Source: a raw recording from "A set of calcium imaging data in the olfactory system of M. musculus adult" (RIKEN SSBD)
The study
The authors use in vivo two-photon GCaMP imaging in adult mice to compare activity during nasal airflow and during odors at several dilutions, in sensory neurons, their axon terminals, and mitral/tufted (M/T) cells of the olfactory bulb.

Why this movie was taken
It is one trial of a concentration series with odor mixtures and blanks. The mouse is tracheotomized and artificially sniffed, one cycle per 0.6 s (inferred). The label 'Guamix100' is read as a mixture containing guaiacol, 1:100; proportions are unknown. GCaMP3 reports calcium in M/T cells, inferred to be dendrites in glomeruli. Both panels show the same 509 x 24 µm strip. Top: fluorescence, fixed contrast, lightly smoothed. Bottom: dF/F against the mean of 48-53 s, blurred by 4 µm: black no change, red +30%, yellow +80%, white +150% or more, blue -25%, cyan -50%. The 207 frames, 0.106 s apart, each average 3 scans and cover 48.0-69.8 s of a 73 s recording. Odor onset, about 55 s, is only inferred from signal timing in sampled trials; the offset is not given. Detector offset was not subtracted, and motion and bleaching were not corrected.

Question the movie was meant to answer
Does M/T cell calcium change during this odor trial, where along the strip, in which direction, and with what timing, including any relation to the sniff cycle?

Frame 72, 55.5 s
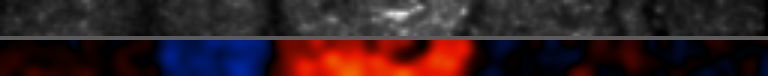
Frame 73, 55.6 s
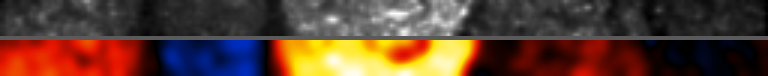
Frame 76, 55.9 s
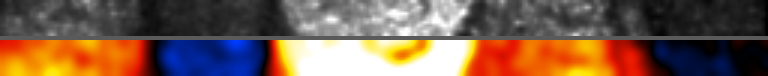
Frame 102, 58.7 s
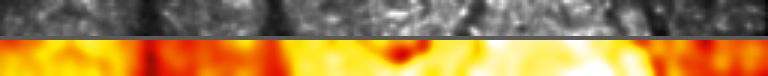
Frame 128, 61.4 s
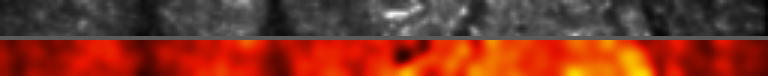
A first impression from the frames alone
One glomerular output responds twice: early peak, fading during odor, then a sustained second excitation as odor seems to leave. Seen: the centre jumps about 30% at 55.5 s, reaches the 150% ceiling, and sinks sniff by sniff to about 30% by 61.4 s. It turns upward at 61.7-62.1 s while three neighbours collapse, then holds about 75-105% to the end. The notes report that weaker guaiacol trials of the series lack this second phase. Inference: the strong dose may push the most sensitive sensory neurons into depolarization block or desensitization, and the second phase would appear as concentration falls back through their working range. Release from presynaptic inhibition of the terminals is the main rival. Mitral/tufted calcium after odor offset could then partly reflect passage through an effective concentration rather than a dedicated offset signal.

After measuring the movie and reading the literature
Smell response fades, then revives after odor ends
In one trial, one spot of a mouse's smell-processing brain region gave a big response to a strong odor that faded while the odor was apparently still on, then came back in step with each artificial sniff after it was apparently turned off, which did not happen at two weak doses.

What is missing comes first. There is one trial at this dose, no sensory-axon movie, and no odor or valve record, so the cause is untested.

What is seen is clear. Each glomerulus gathers axons of one sensory-neuron type, and its mitral/tufted dendrites carry the output. In the central glomerulus, output jumps on the first odor sniffs, fades over six seconds, then revives as three neighbours collapse. Floor-subtracted signal goes from 399 to about 85, then about 225 to the end of the excerpt (baseline SD 5.5). The rise is in sniff-locked steps from about 62.1 s and fills 18 of 18 blocks of the domain, against 2 of 43 elsewhere. Drift is under half a source pixel. Scan averaging, baseline choice and excerpting could not produce it.

Dose matters. At 1:2700 and 1:8100 the same glomerulus responds as strongly at first, holds nearly steady and falls smoothly (0/18 blocks rebound in each; blank 0/18). At 1:300, of another mixture, fading is mild and a brief rebound appears (18/18). Dose and odor identity are not fully separated.

Why would it revive? Release from inhibition alone is not enough: in clean air this glomerulus hardly follows the sniff (1-3 units before odor), while the second phase follows it by 35-51. It needs sniff-gated excitation, most simply lingering odor or outlasting transduction (inference). The reader predicted that sniff phase should match a weaker dose. It moves from 232-234 deg in the odor to 289 deg just after, the 1:300 value (284-296), short of 1:2700 (309-317). That favours a fall in effective drive.

Several measurements go against simple washout. The plateau is flat for seven seconds and its phase then drifts back to 263 deg, while the 1:300 tail decays and lags. The rightmost glomerulus also shifts later after offset in all 4 odor trials. The leftmost, responsive even at 1:8100, goes silent and loses its sniff rhythm. Two other domains rebound at weak doses, so post-odor rises here do not require strong-dose fading. Adaptation, inhibition or unequal clearance of mixture components must contribute.

Depolarization block is documented in OMP-knockout sensory neurons, with heterozygous ones resisting it. Inhibition is at least as plausible, and high-dose adaptation of glutamate input is known.

The nearest paper I opened reports on and off responses together in 28 of 500 output measurements. What remains new is the sequence of high-dose fading, revival and phase shift, in one glomerulus. The source paper was unavailable and may plot it. This is a real single trial and a new case of a known kind; repeats and axon recordings would decide the mechanism.

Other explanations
Components may combine, so percentages overlap.

1. Sensory-neuron depolarization block or desensitization, relieved at offset: about 25%. For: dose-dependent fading; D1 loses airflow modulation; OMP-knockout neurons are silenced this way. Against: heterozygous neurons there keep firing; D3 sniff modulation shrinks in proportion to the mean (about 10-12%) instead of vanishing first. Untested: no axon recording.

2. Intra- or interglomerular inhibition, including presynaptic GABA-B: about 30%. For: D2 rises as D3 fades and falls as D3 returns; sensitive M/T glomeruli lose output at high dose, attributed to inhibition. Against: D2 recovers to baseline by 69 s while D3 stays high; release alone cannot supply drive, since D3 is flat in the blank (-2 to -7).

3. Unequal clearance of mixture components (one sticky ligand for D3): about 25%. For: flat plateau; D3 and D5 stay high while D1 is silent. Against: does not explain fading during odor. Composition unknown.

4. Circuit afterimage or M/T rebound: about 10%. For: D2 and D4 show post-odor rises at weak doses too. Against: strong sniff locking of D3.

5. Second valve event or delivery fault near 62 s: about 10%. For: no valve record, no repeat. Against: Acp300 rebounds at nearly the same time; D1 and D2 do not respond again.

6. Motion, focus or display artefact: under 2%.

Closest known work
PMC8474650 (opened): nearest. Two-photon imaging of bulb output glomeruli; 28/500 measurements had both an on and an off response, and complex dynamics were not seen in the inputs. Same: ON plus OFF in one M/T glomerulus. Left as new here: the OFF phase following fading during the odor, its absence at weak dose, and the sniff-phase comparison, all from one glomerulus.

PMC8059884 (opened): in sensitive glomeruli, glutamate input to M/T cells turns from sustained to strongly adapting at high dose, while weakly responsive ones facilitate. Matches D3 and D2 during odor; passages read mention slow return after offset, no second excitation.

PMC11908152 (opened): nearly half of M/T glomeruli are non-monotonic with dose, more so when sensitive, explained by inhibition. No post-odor phase in passages read.

PMC6397952 (opened): some M/T cells respond to concentration decrements across sniffs; spikes, concentration steps.

PMC7198493 (opened): depolarization-induced silencing of receptor neurons in OMP knockouts; mechanism only.

PMC4219419 (opened): mitral cells occasionally show off-responses. PMC3578271 (opened): OFF responses in juxtaglomerular cells.

PMC5890244, PMC5719977 and PMC4585128: opened by keyword, nothing matching found.

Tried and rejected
Motion or splicing (rejected). Phase with a period fitted per trial from D5 (rejected: 0.605 s here against 0.597 s in the blank, giving spurious drift); repeated with 0.5975 s and +/-0.001 s and bootstrap errors. D3 phase relative to D5 (not relied on because D5 shifts 17-72 deg after odor in every odor trial; on that reference D3 appears to advance after offset, against my reading). Spatial pattern as evidence for a different cell set (no: early and post-odor patterns correlate at 0.82-0.83). Rebound as unique to D3 across trials (rejected: D2 and D4 rebound at weak doses). Opening the next trial, file 30 (not available).

